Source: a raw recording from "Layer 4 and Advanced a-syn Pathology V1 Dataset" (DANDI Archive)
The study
Alpha-synuclein preformed fibrils, which seed Lewy-like aggregates, were injected into mouse primary visual cortex (V1), and neuronal calcium was later imaged there in vivo. Scnn1a-Cre:GCaMP8s mice were imaged 3-6 months after injection to follow layer 4; another line was used for advanced pathology.

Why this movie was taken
It is one of many runs collected to follow V1 activity, here 5 months after injection. The file does not say whether this mouse received fibrils or was a control. The run is labelled DG, read as drifting gratings; stimulus times are not stored. Two-photon imaging of GCaMP8s, targeted mainly to layer 4 excitatory neurons; it brightens when they fire and does not label aggregates. Left: fluorescence, fixed contrast. Right: the same field as dF/F against each pixel's 30th percentile in this clip, 0% (black) to +75% (white); fine speckle is noise, embossed edges are tissue motion. The clip is an excerpt (raw frames 252-851 of 1500, recorded at 10 Hz), 4 averaged per frame, 0.4 s apart, 0-59.6 s. Frames were rigidly aligned and smoothed; bleaching was not corrected. Scale not recorded; the picture may be rotated or mirrored.

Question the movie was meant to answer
Which cells in this field change in calcium signal during the visual stimulation run, when, and are any changes shared between cells?

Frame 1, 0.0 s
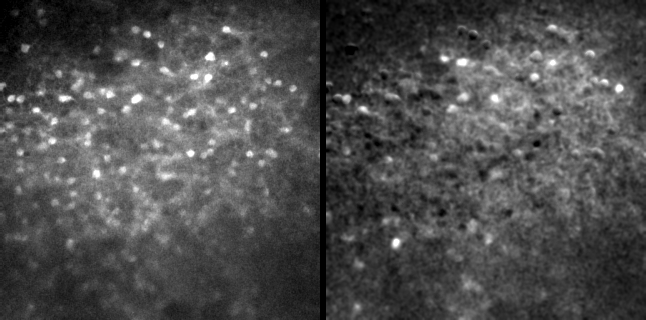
These are mostly layer 4 excitatory neurons of mouse V1, the main cortical target of visual input from the thalamus, imaged 5 months after injection. In V1 generally, thalamic axons and neighbouring layer 4 cells excite these neurons, and each tends to fire best for a particular part of the visual field and often a preferred grating orientation or direction. Spikes open voltage-gated calcium channels, and the calcium that enters binds GCaMP8s and brightens the soma; the surrounding haze pools signal from dendrites, axons and out-of-focus cells. The run asks which neurons join in during probable drifting gratings and whether they do so together. It cannot show aggregates, and whether this mouse received fibrils is unknown.

At the start the network is already active, but sparsely. Many somata are bright in raw fluorescence, which reflects resting calcium, indicator level and focus as much as firing, yet only a scattered minority stand well above their own baseline in dF/F, including a few compact cells in the densely labelled band and one isolated cell at its sparsely labelled margin. The haze is raised over most of the field and most strongly around the upper central cells, about 40% there against roughly 20% elsewhere. Shared local input could add to it there, but so broad a rise may also be a change in overall brightness or focus. Crescent-edged cells partly reflect tissue shift, so I would not count them as responders.

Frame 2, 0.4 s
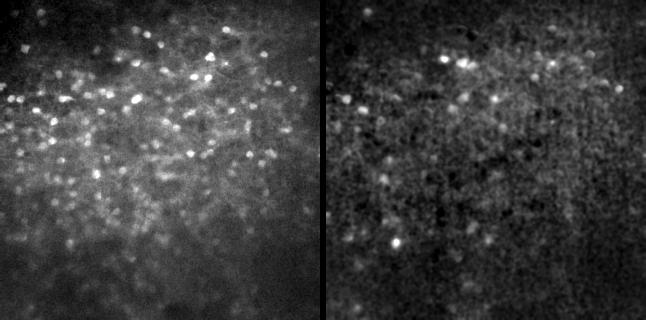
The shared background falls while a small set of neurons stays active. The haze drops within 0.4 s over most of the field, including around the upper central cells, a speed GCaMP8s could follow if a burst of common input to dendrites and axons had just ended. Most embossed edges vanish at the same time, however, so the tissue also settled, and a small focus or overall brightness change could explain much of the drop. That weakens any reading of the haze as visual input.

Against this darker background, the upper central pair and the isolated cell at the band's sparse margin remain strongly raised, so they probably kept firing or still hold calcium from a recent burst. The compact cell at the end of the band near the field edge has dimmed, consistent with calcium being cleared after firing slowed. A neighbour beside the upper pair and a few scattered cells now look brighter, but one frame after motion is too little to call them new responders. Somatic activity is therefore not simply following the neuropil.

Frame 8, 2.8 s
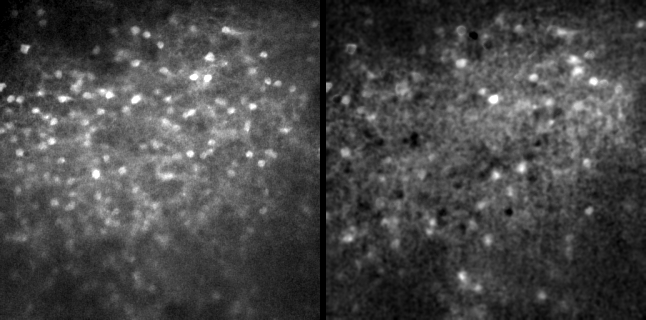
Activity passes from one small group of neurons to another. The isolated margin cell and the upper central pair fade over about a second, as expected when firing stops and calcium is pumped out and released from GCaMP8s. One of the pair then brightens again by 2.8 s while its partner stays dim, so the two are not locked together. Meanwhile a mid-band cell, already raised at the start, dips at 0.8 s and then climbs steadily to more than twice its baseline, probably through sustained firing. Two cells below it rise together at 1.2 s, but one dips at 2.0 s and recovers, so their shared onset does not mean identical firing.

From 1.2 to 2.0 s a cluster on one upper flank of the band also rises, and a cell at the opposite end flares at 2.0 s; the surrounding neuropil ends higher than its 0.8 s low. Overlapping rises in cells and haze suggest common, perhaps visual, input. However, the haze rises, dips and rises again across the field, and edge artefacts persist, so movement or a brightness change could contribute. Without stimulus times, a grating response remains a guess.

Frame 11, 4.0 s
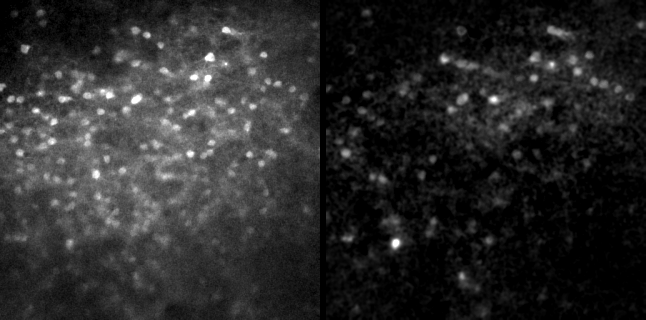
The shared neuropil signal collapses while individual neurons keep their own time courses. The haze stays raised through 3.6 s, then falls across nearly the whole field by 4.0 s, including the sparsely labelled zone. Common input may have ended, but resting somata and the haze around them dim by nearly the same proportion, as expected mainly from a change in overall brightness or focus. I would therefore trust the earlier link between haze and visual input less.

The strongest cell is the isolated one at the band's sparse margin, which was bright at the start and had faded by about 2.4 s. It climbs again from 3.2 s, is very bright at 3.6 s and remains so at 4.0 s as its surroundings darken, which suggests a second, private burst in the same neuron. The mid-band cell stays strong until 3.6 s, then weakens, whereas the two cells below it fade from 3.2 s, so that pair's activity was brief.

Several cells along the upper edge emerge from 3.6 s. Shared drive is possible, but elongated processes sharpen there too, so a focus change could reveal them together.

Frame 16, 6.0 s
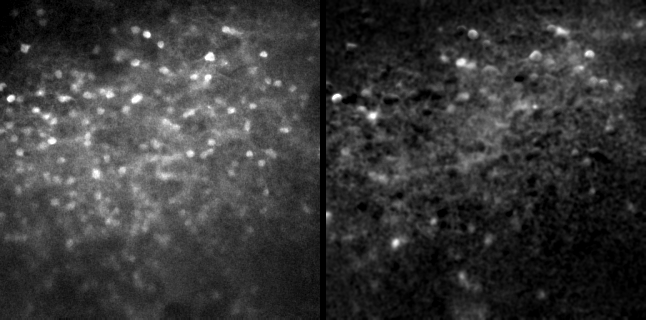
The active set turns over: as neurons from the last group lose calcium, another few join. The mid-band cell fades through 4.8 s and is close to its surroundings by 6.0 s. The isolated margin cell instead stays strongly raised, dipping only a little at 5.6 s and recovering at 6.0 s, so it probably keeps firing rather than clearing the calcium of one burst.

At 5.2 s a cell at one end of the dense band jumps up and stays bright. Its neighbour at the field edge climbs more gradually and is strong by 6.0 s, also in raw fluorescence. One cell in the upper cluster and another on the upper flank build over the same period. These overlapping rises could reflect shared visual drive, but their different time courses suggest each cell is recruited separately.

The neuropil stays low until 4.8 s, rises at 5.2 s, dips, then rises again at 6.0 s. That last rise comes with crescents and below-baseline holes at somata, so tissue movement contributes, and I trust only the cells already raised at 5.2 and 5.6 s.

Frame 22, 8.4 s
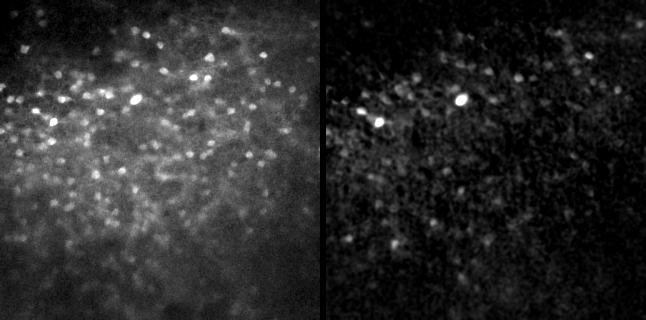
A few neurons now fire hard in staggered order while the surrounding network quiets. A large neuron in the upper middle of the dense band, only mildly raised through 6.8 s, jumps at 7.2 s and stays very bright in both signals to 8.4 s. GCaMP8s decays quickly after brief firing, so a plateau over a second long probably means repeated spikes keep calcium entering. Near one end of the band, a second cell surges at 7.6 s and its close neighbour builds behind it; both stay raised. Overlapping activity with separate onsets could reflect common visual drive reaching cells with different tuning, but this is a guess.

The earlier group separates: the band-end cell is fading by 6.8 s, whereas the upper-flank neuron strengthens, holds from 6.8 to 8.0 s and then drops. The isolated margin cell dims mainly after 7.6 s. At the field edge beyond the band, one compact structure flares briefly at 7.6 s. The field-edge band cell drops sharply at 6.4 s as the tissue shifts, so motion may have exaggerated its 6.0 s peak. Neuropil partly recovers at 7.2–7.6 s, then falls by 8.4 s while the three strongest somata persist, so haze cannot explain their signals.

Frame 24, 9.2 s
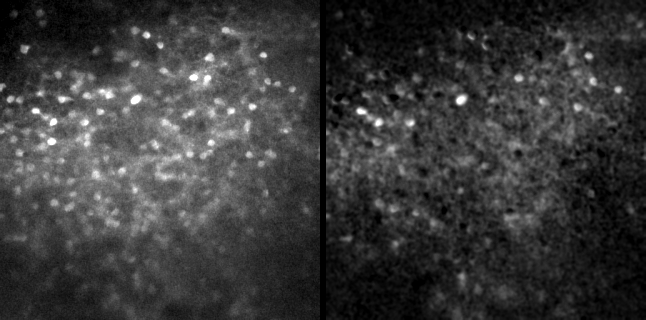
The shared neuropil signal rises again as the strongest neurons begin to lose calcium. The large neuron in the upper middle of the band shrinks from its peak through 8.8 and 9.2 s but stays high, consistent with slowing spikes and calcium being cleared. Of the two neighbours near the end of the band, the one that surged first dims by 9.2 s, while the later one holds or strengthens, so they remain only loosely coupled.

At 9.2 s another cell beside that pair, already creeping up at 8.8 s, lights up, and several compact cells on the opposite upper flank rise together. They are not all new: the flank neuron that fired from 5.2 to 8.0 s rises with them, and another had been slowly gaining since about 7.2 s. The haze builds over the same two frames and is broadest through the mid-field. Shared synaptic drive, perhaps visual, could recruit them. However, crescents and dark somatic holes return at 9.2 s, so tissue shift probably exaggerates the rise, and the true newcomers need to persist before I count them.

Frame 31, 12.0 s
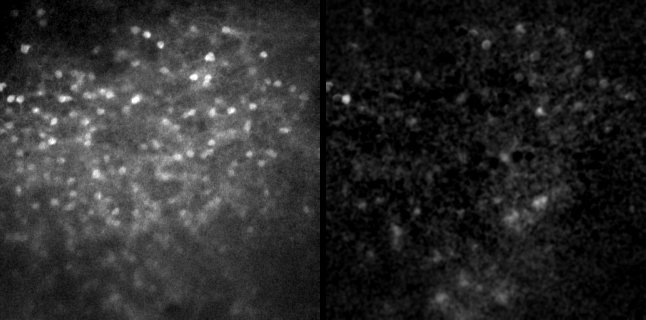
A local group of neurons on the upper flank is active together with its surrounding neuropil, then the network quiets. Several newcomers from 9.2 s persist, so I now count them as responders. Two flank cells strengthen to a peak around 10.4 s, when the haze and an elongated process beside them are also brightest. Because that haze is concentrated there, shared synaptic input, perhaps visual, is more plausible than for the earlier field-wide rises, though edge artefacts remain. The uppermost of them, the flank neuron already active from 5.2 to 8.0 s, fires again and stays bright past 11 s as the haze falls.

Meanwhile the large neuron declines steadily to near baseline, and the pair near the band's end fades, while the cell beside them peaks at 10.4 s and dims more slowly. A row below the band is active mainly at 9.6–10.4 s; one of its cells keeps building to 11.2 s.

By 12.0 s an end-of-band cell remains raised, and so does a lower patch that has been active since 9.6 s, so focus alone does not explain the patch. Blurred cells in the sparse zone emerge as the haze collapses, and a focus change probably contributes to those.

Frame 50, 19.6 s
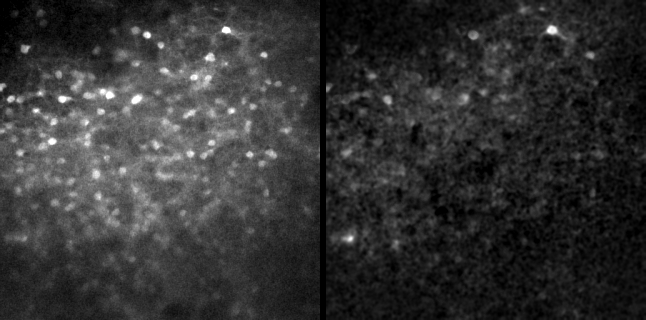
The network falls into a lull, then firing rebuilds patchily. By 13.2 s nearly the whole field, neuropil included, sits at or below baseline; it recovers weakly at 14.4 s and drops again at 16.0 s. Few somata stand out from their own surroundings in this period, so the lull in firing is probably real. The trough itself is another matter: somata and surrounding haze dim in almost equal proportion, which fits a change in overall brightness better than input withdrawn from the neuropil alone. Values below baseline do not prove silence. The blurred cells of the sparse zone are gone by 13.2 s, while one band cell stays raised at 14.4 and 16.0 s, so its calcium outlasts the shared signal.

At 17.2 s a pair at the band's end and two cells on the opposite side rise first, with faint haze near the pair. One of those two peaks at 18.4 s as haze spreads, though crescents implicate motion. By 19.6 s fewer edges remain and haze persists along the upper band, favouring some real local input. An upper-edge neuron now fires strongly, its attached process brightening too, probably from calcium in a proximal dendrite. The compact structure at the field edge that flared at 7.6 s is active again.

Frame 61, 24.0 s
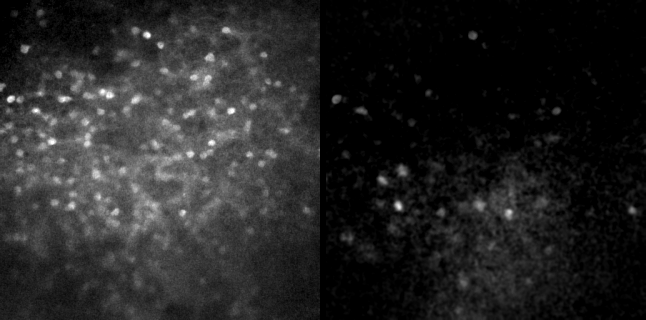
A small local group of neurons is recruited step by step below the dense band, while the earlier responders clear their calcium. Two neighbours are raised at 20.4 s, during tissue movement; one stays strong through 23.2 s, whereas the other fades by 21.6 s and does not return. From 22.0–22.4 s two other neighbours join, and the three cells are all bright at 23.2 s. Shared input to neighbours is plausible, but their staggered onsets argue against one synchronous drive. By 24.0 s the first two of these are fading and the last remains strongest.

The upper-edge neuron fades by 22.4 s, consistent with a finished burst. The structure at the field edge persists, fluctuating, through 23.2 s, and an adjacent one in the same short row brightens from 22.0 s, so I count these as responses of a compact row rather than one spot. Two band cells flare around 21.2 s and decay, and others on the opposite flank peak near 22.4 s.

At 24.0 s signal collapses across the upper field, yet haze remains around two active cells lower down. Withdrawn local input could contribute, but so broad and abrupt a drop suggests an uneven focus or brightness shift.

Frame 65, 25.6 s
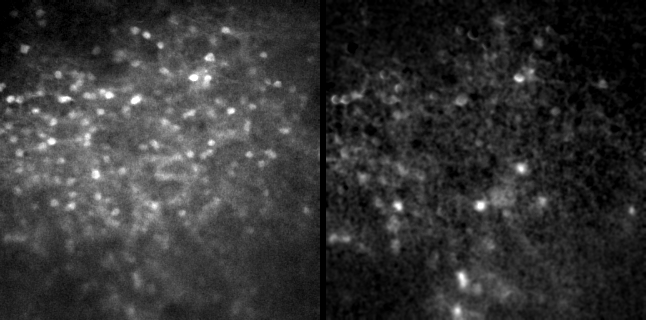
A handful of neurons keep firing through a brief field-wide trough, and then shared signal and new cells return. At 24.4 s haze is lost from nearly all of the field, including most of the lower part spared at 24.0 s, yet somata stay sharp, so the uneven focus shift I suggested is not enough on its own; a global brightness change or withdrawn input could add to it.

Below the band, the third neuron of the trio stays bright throughout while its two partners fade. Of the two active cells beside it, one clears its calcium and the other climbs to a plateau by 25.2 s, so neighbours again separate, probably through different firing. Two neurons in the dim zone build together from 24.4–24.8 s, before the haze recovers, suggesting shared drive. A mid-field cell joins at 25.2 s and strengthens by 25.6 s. The short row at the field edge is active again, but now its outermost element is the brightest, so its parts do not change as one unit.

A second upper central pair, distinct from the pair active at the start, brightens in raw fluorescence, so firing is likely, but crescents there mean that motion inflates both this and the returning haze.

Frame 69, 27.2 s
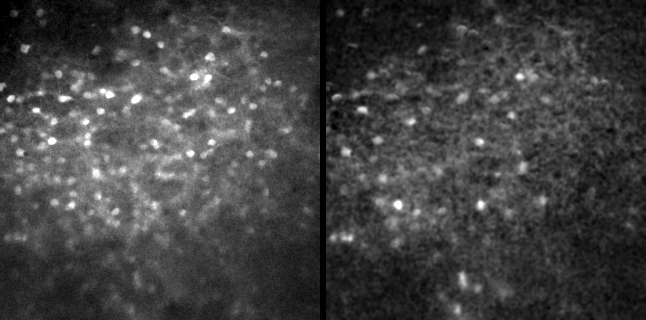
The active set hands over again: one group of neurons is losing calcium while another builds with the shared signal. One cell of the second upper pair fills in from a crescent at 25.6 s to a uniformly bright soma at 26.0–26.8 s, then dims slightly. That supports a real burst and makes motion a smaller part of its signal than I suggested. Its partner rises only mildly, so the two remain loosely coupled.

The mid-field cell fades after 26.4 s and the two dim-zone neurons decline together, probably as firing slows. Two neurons along the lower flank of the band stay bright; one of them, the third of the earlier trio, climbs on to about twice its baseline, consistent with sustained firing.

From 26.4 s several band cells emerge; one near the band's end is strong by 26.8 s, while another in mid-band climbs more gradually to 27.2 s. Haze broadens alongside them, which fits shared, perhaps visual, drive. Edge artefacts persist and the rise is nearly field-wide, so a focus or brightness change may add to it, but the fading neurons show that it does not dictate somatic activity.

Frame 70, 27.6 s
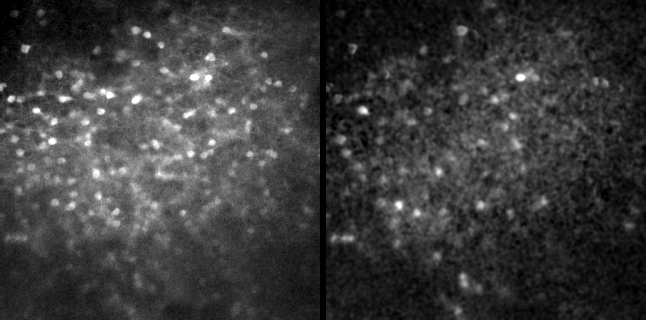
The active neurons change over quickly, but some that seemed to part company are moving together. Both neurons along the lower flank of the band lose about a quarter of their signal; the brighter one only looks unchanged because it is still near the top of the displayed range. Both are probably slowing. Between them, a weakly raised cell strengthens. A cell in the middle of the band also brightens, as does a fainter cell near the field edge; each needs to persist before I count it.

The mid-band cell that had climbed to 27.2 s falls by roughly the same fraction as the lower-flank pair, so slowing firing or a small loss of shared brightness would explain it. The neuron near the band's end still gains, and the active cell of the second upper pair brightens again while its partner stays weak.

An upper-edge neuron fills in from a crescent, which makes firing more likely, but edge artefacts persist elsewhere. The haze slips a few percent overall instead of rising, so the cells still gaining are not following one shared signal.

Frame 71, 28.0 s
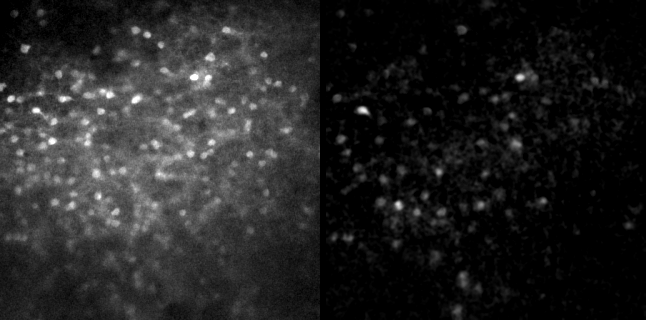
The shared neuropil signal collapses within 0.4 s, exposing neurons that still hold calcium. The haze falls to or below baseline over most of the field, including the sparsely labelled zone. As in the earlier troughs, withdrawn input may contribute, but so broad and abrupt a drop points to an added focus or brightness change. Most somata dim too, so a modest drop in a cell need not mean that it stopped firing.

The strongest neuron on the band's lower flank and the neuron near the band's end remain clearly raised, consistent with continued firing or slow calcium clearance, although the latter now has a crescent edge. The higher band neuron persists above its darker surroundings, so I now count it; the fainter dim-zone cell largely fades. The cell between the lower-flank pair and the upper-edge neuron lose more signal than several neighbours, suggesting that their own bursts ended. A few weak cells now stand out in mid-band and on the lower flank, perhaps only because the haze has gone.

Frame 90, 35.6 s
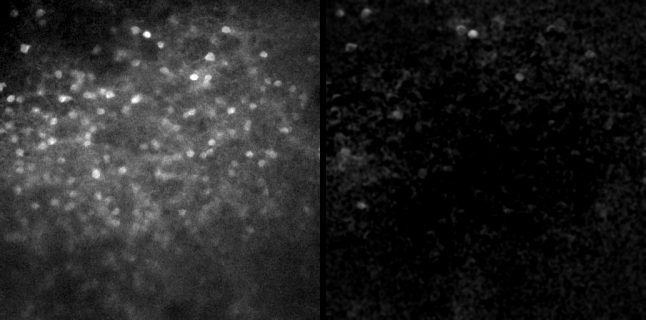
The network sinks into another lull, with only a few neurons firing. The end-of-band neuron falls to near baseline by 29.2 s, and most lower-flank responders fade by 30.4 s, probably as firing stops and calcium is cleared. The active cell of the second upper pair stays strong through 30.4 s and weakens by 32.0 s, so its burst outlasted theirs.

A neuron near one end of the lower flank, only briefly and weakly active before, is bright from 29.6 s; it then decays slowly, brightens again near 34.8 s and is still faintly raised at 35.6 s. By 32.0 s an upper-edge neuron and a cell below the second upper pair stand out against almost no haze. The latter is nearly gone by 33.2 s. The upper-edge neuron also falls close to baseline at 32.4–32.8 s, then fires a second burst from 33.2 s that peaks at 34.0–34.4 s and dims.

That second burst is not solitary: its neighbour, a cell below the band and several scattered neurons elsewhere peak within 33.6–34.4 s, which suggests a brief shared drive. Haze returns at 29.2 and 33.2 s, and embossed edges at 33.2 s implicate movement, so weaker members of this group are less certain.

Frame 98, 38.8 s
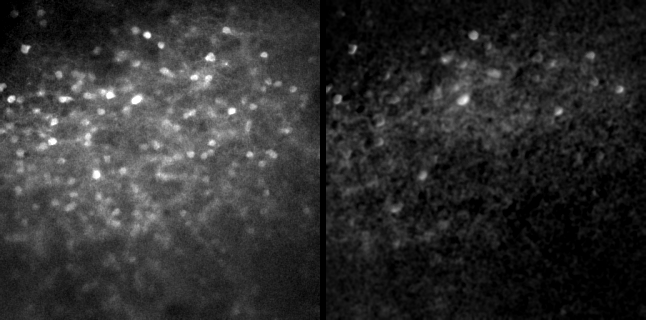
The field drops into its deepest trough so far, then activity rebuilds from a few neurons to a local patch. Around 36.0–36.8 s almost the whole field is below baseline while raw somata stay sharp. Somata and haze dim by nearly the same fraction, so a change in overall brightness is the main suspect, although few somata were firing anyway.

Before the haze recovers, the upper-edge neuron brightens again with an adjacent cell at 37.2 s. It peaks near 37.6 s, a third burst in that neuron; its neighbour fades sooner. Two cells on the opposite flank and one below the band also rise by 37.6 s, again with differing time courses.

At 38.4 s the large neuron in the upper middle of the band, the same cell that fired at 7.2 s, begins a strong rise, and by 38.8 s haze is concentrated around it while the lower field stays dark. That uneven spread favours real local synaptic input, perhaps visual, although embossed edges show that movement contributes. A lower-flank cell strengthens over the same two frames.

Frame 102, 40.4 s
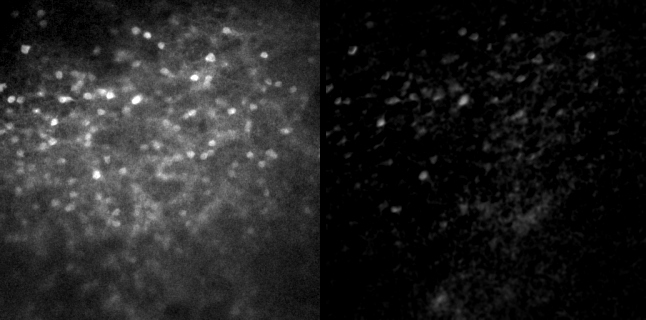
A local burst peaks and breaks up as the shared signal slides away from it. The large upper-middle neuron is brightest at 39.2 s, when a faint process leading from its soma also lights up, probably calcium in a proximal dendrite during strong firing. A close neighbour rises with it but is nearly gone by 40.4 s, while the large neuron dims more slowly, so shared drive seems to have produced bursts of different strength. A third band cell jumps at 39.2 s, peaks at 39.6 s, then declines; the lower-flank cell stays raised to 40.0 s before weakening.

The haze evens out at 39.6 s, concentrates below the band by 40.0 s, then collapses over most of the field, leaving a faint deep patch. Input shifting across cortex could do this, but blurred deep structures emerge as they did at 12.0 s, and elongated edges fill the upper field at 40.4 s, so uneven focus change and movement probably contribute. That also weakens my reading of the 38.8 s haze as local synaptic input.

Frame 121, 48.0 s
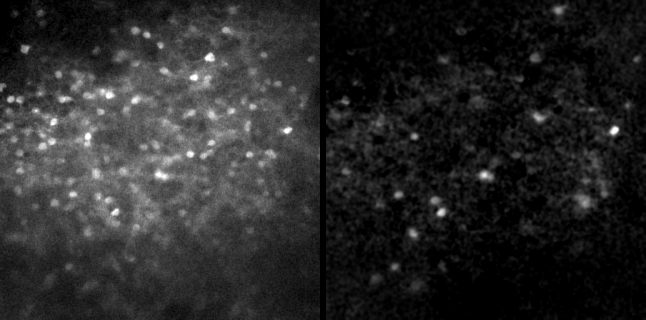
The network settles into a sustained local pattern, with several neurons staying active far longer than the earlier brief bursts. A neuron at the sparser end of the band, near the field edge, is intensely bright by 41.6 s and remains so to 48.0 s. GCaMP8s would not hold calcium signal that long after one burst, so this probably reflects repeated firing. Below mid-band, two touching cells build together from 42.8 s and peak at 43.6–44.0 s; one then stays strong while the other sinks, so close neighbours share an onset but not a time course.

Near the edge neuron, a patch of haze and blurred cells persists through the field-wide troughs at 44.0 and 46.8 s, favouring real local activity over global brightness change. The broad haze at 45.6 s comes with embossed edges, so movement contributes.

Other cells join separately: a band cell flares at 45.6–46.0 s and falls back to a lower, lasting level, an upper central cell peaks at 46.0 s, and a group below the band comes on together at 46.0 s and persists. The large upper-middle neuron is already quiet by 41.6 s.

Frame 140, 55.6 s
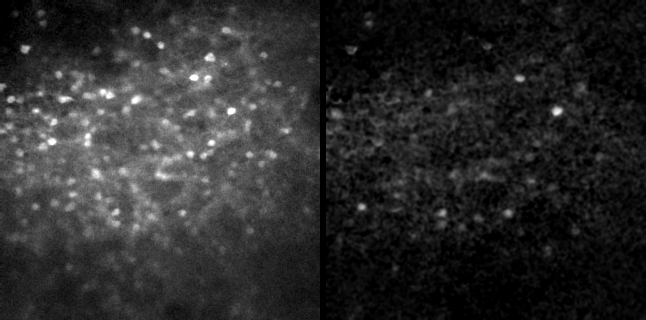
Most of the sustained pattern ends, and a different set of neurons takes over after a deep trough. Through 50.4 s the edge neuron, the touching mid-field cells and the group below the band stay active, and two of that group strengthen, consistent with continued firing. Two touching band cells separate in time: one is already raised, while its neighbour jumps at 50.0 s.

By 52.0 s nearly the whole field is below baseline, yet these same somata stand faintly above it. Somata and haze have dimmed in similar proportion, so overall brightness or focus probably changed, with withdrawn input possible on top. By 53.2 s haze has returned but the edge neuron has not, so its roughly 10 s of activity has really ended. One cell of the group below the band lasts about as long: raised since 46.0 s, it rebounds at 54.0 s alongside another cell and is still above baseline at 55.6 s as both weaken.

The active cell of the second upper pair fires strongly at 53.2 s with two cells below it, amid haze that suggests shared, perhaps visual, drive. It is fading by 54.4 s; a band neuron on the far flank surges at 54.0 s and stays raised to 55.6 s. Crescents at 54.4 s implicate movement, so weaker newcomers remain uncertain.

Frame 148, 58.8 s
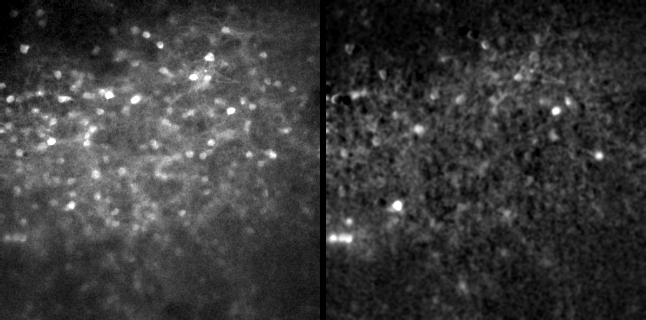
A few neurons hand over to another few while the shared signal is low, and that signal returns only afterward. The far-flank band neuron stays strong until 57.2 s, dips at 57.6 s and is bright again at 58.8 s, so it probably slowed rather than stopped firing. The earlier responders below the band mostly fade by 57.2 s.

Meanwhile another cell below the band, the same one that outlasted its two neighbours at 22–28 s, builds from 56.8 s to become the strongest in the field, consistent with sustained firing. An end-of-band cell is strong by 57.2 s, and a cell on the opposite flank climbs at 57.2–57.6 s and holds through 58.8 s. These overlapping rises could reflect common, perhaps visual, drive, but their unequal courses again argue against one synchronous burst.

At 58.8 s the broad haze comes with crescents and dark somatic holes, so movement inflates it. The short row at the field edge, barely raised at 58.4 s, now flares strongly in all its parts. Its parts were also active in earlier episodes, each with its own strength, so a real response is likely; adjacent cells fit that better than one process, although movement may add to the size of this flare.

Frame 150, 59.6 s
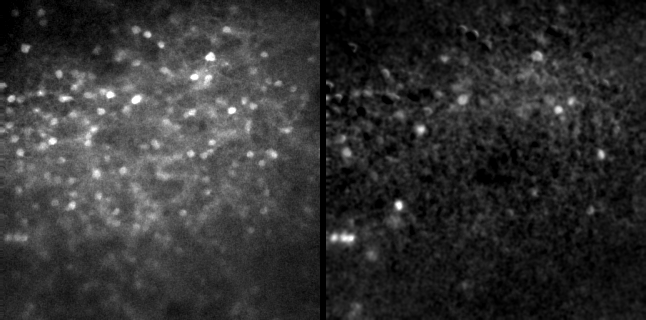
The shared signal withdraws unevenly while a few neurons keep their own calcium courses. By 59.6 s haze has dropped over the mid-field, part of it below baseline, but lingers along the upper band. Fading input could contribute, yet dark somatic holes persist and blurred patches emerge in the sparse zone, so movement or focus change probably does too.

The strongest cell below the band stays bright but dims by about a quarter, and the far-flank band neuron weakens after its rebound at 58.8 s, consistent with slower firing and calcium clearance. A mid-band cell holds steady, while an end-of-band cell strengthens at 59.2 s. The large upper-middle neuron, which fired at 7.2 and 38.4 s, is moderately raised and looks uniform, making a third, weaker bout of firing plausible; an upper central cell that peaked at 46.0 s is rounder but only slightly above its surroundings. The row at the field edge persists for a third frame without shifting position, which favours calcium in real structures over displacement.

The excerpt thus ends as it ran: sparse, staggered somatic activity with partly shared background changes, none of which can be assigned to gratings without stimulus times.

